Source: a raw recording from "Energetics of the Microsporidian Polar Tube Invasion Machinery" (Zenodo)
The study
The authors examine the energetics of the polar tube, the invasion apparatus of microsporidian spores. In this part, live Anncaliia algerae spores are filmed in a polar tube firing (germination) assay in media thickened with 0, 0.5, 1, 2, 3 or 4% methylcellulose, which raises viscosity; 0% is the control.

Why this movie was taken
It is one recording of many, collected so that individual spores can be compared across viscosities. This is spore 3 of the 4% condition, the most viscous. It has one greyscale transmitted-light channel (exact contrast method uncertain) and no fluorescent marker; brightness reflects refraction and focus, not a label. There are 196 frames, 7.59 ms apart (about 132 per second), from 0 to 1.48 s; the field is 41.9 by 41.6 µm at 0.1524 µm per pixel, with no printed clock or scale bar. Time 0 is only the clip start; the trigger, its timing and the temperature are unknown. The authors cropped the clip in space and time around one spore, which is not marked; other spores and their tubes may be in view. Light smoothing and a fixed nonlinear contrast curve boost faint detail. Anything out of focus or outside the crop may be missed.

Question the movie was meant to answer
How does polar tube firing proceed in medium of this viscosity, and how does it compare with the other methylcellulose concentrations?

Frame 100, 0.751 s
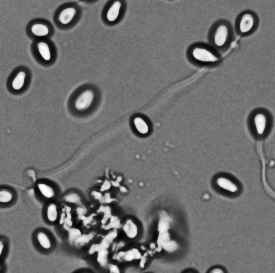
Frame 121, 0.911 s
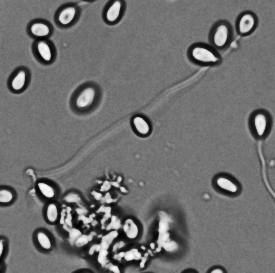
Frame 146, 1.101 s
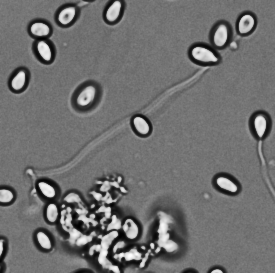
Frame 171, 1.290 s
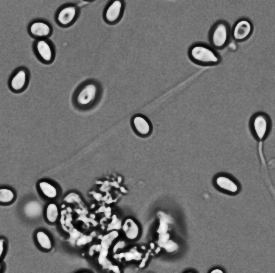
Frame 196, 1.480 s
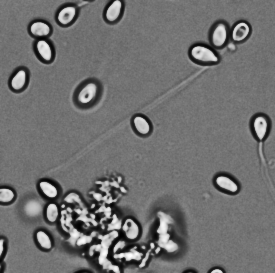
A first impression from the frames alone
Cargo seems to emerge before its tail has left the parent, so it may span the whole tube. A faint haze lies below the lower-left spore by 1.055-1.093 s, and a pale round body is there at 1.138 s, while the tube still has full contrast and the parent is still partly bright. The body is complete by about 1.16-1.18 s, when the tube dims. The far end therefore swells before or while the near end empties. A sphere of 2-2.5 µm holds about 4-8 µm³, which spread along 40 µm of tube would need a width of about 0.4-0.5 µm. I infer that the sporoplasm may be drawn into a continuous thread occupying spore, tube and exit at once, rather than travelling as a short slug. Body size is uncertain because it is out of focus.

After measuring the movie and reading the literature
Drop forms before the tube starts to fade
In all five spore discharges that could be timed, a drop began to swell at the far end of this parasite's injection tube 15 to 70 thousandths of a second before the measured part of the tube began to fade, which fits a long column of cargo but does not prove that the tube was filled with cargo.

Untested first: nothing here identifies what fills the tube. Whether it is cargo needs a cytoplasmic or membrane label, and the 0% control condition gave no usable event.

A microsporidian spore empties itself through a very narrow tube. The first reader proposed that the far end swells before the near end has emptied, so the cargo may span the whole tube. The timing is right. In this movie the distal body starts its steep rise at frame 146 while the measured tube, 10-35 um from the parent, is at full contrast. The nearest third begins to fade at frame 148 or 150, depending on the baseline. Half-fading then runs from spore to tip at about 0.9 mm/s.

With one detection rule for body and tube, the body comes first in 5 of 5 discharges in four movies, by 2-9 frames. The claim is limited to these five events at 1% and 4% methylcellulose. Results against it: at half-change the main movie itself is reversed by one frame (4 of 5 keep the order); the 10% rule ties in one event; an ordered spore-to-tip front is clear in only 2 of 5; in 4% spore 8 the near 25 um were not measured. The early haze at 0.86-1.09 s cannot be told from defocused tube.

Could the data handling have made this? Spatial smoothing is 0.09 um and no temporal averaging is stated. The contrast curve is nonlinear, so percentages of brightness are not percentages of volume; onset order is less affected. The clips are single-plane, cropped and author-selected, so material out of plane or frame is lost, and video compression effects were not tested. Detectability also matters: a small bright body may pass threshold sooner than a faint tube change. Whole-field lighting or focus is excluded, because a neighbouring tube stayed constant while its partner emptied.

The favoured reading is a cytoplasmic column longer than the measured tube, with short nuclei inside it. Nuclei are known to travel compactly and pause. The rivals are non-cargo material ahead of a slug, supported by the long-lived tip haze in 4% spore 4 and a tip-bubble model in Nosema, and tube narrowing or tension, supported by near-simultaneous fading in three events. The 0.4-0.5 um bore is unsupported, since a body kept enlarging after its tube faded.

The nearest paper opened, PMC7526891, shows the same emergence and nuclear pausing in this species; extended sporoplasm and wider filled tubes are in PMC10931468. What remains new is the order in five events and a visible fading front in two.

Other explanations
1. Early body and tube filling are original tube content, membrane or fluid ahead of a shorter cargo slug: about 25%. For: full contrast from extension on; long-lived tip haze in main and 4% spore 4; polaroplast tip bubble proposed in Nosema. Against: the rise from frame 146 continues smoothly into the final body. Not separable without a label.
2. Fading is tube narrowing, straightening or tension, not tail passage: about 15% as sole cause. For: the tube straightens and the parent is pulled along; 1% spore 4 right shifts 0.3-0.45 um during fading; fading is near-simultaneous along the tube in 3 of 5 events. Against: little shift in main and 1% spore 5.
3. Early signal is only defocused tube: undecidable for the 0.86-1.09 s haze; excluded for the rise from frame 146.
4. Illumination or whole-field focus: excluded by background disc and neighbour tube.
5. Processing: see full report; cannot create the order by itself, but makes fractions unreliable.

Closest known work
Nearest: PMC7526891 (opened, passages). Same species, live imaging; round cargo emerges after a static phase; elongated nuclei move at about 270 um/s and pause. Left as new: the body-before-fading order (5 of 5) and a fading front (2 of 5).
PMC10942582 (opened, passages): source paper; final expulsion by buckling; differs as above.
PMC10931468 (opened, passages): Vairimorpha cryo-ET; cargo-filled tubes over 120 nm, empty under 120 nm; sporoplasm likely in extended conformation. Same idea of extended cargo; static images.
PMC10865828 (opened, passages): Nosema; tubes 80-110 nm without and 120-205 nm with vesicles, vesicles discontinuous; polaroplast bubble at the tip. Partly favours rival 1.
PMC10468886 (opened, passages): review; tube can widen to 600 nm.

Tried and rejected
My first lead times compared body onset with 80% or 50% tube contrast, which favours the body; replaced by one rule for both. The order survived at onset in 5 of 5 but not at half-change in the main movie, and tied at 10% in 4% spore 8. Whole-tube sigmoid fits gave non-monotonic fronts in 1% spore 5 and spore 4; mid-tube peak-to-trough contrast gave rho 0.96, 0.85, 0.13, 0.88 and 0.33 at half-fade (1% spore 5, spore 4 right, spore 4 left, main, 4% spore 8). Spore 4 right was called a front earlier; its thirds are not ordered, so that claim and its 2.6 mm/s speed are withdrawn. Onset of fading (flat-baseline 5 sd) is ordered near<middle<far in 1% spore 5 and main only; the trend-corrected rule orders 1% spore 5 only. Body onset varies with method: spore 5 246-249, spore 4 right 136-138, spore 4 left 123-126, 4% spore 8 289-293. The a check 'bgctl' band crossed spores and is not a control. Front acceleration and tube bore could not be measured.

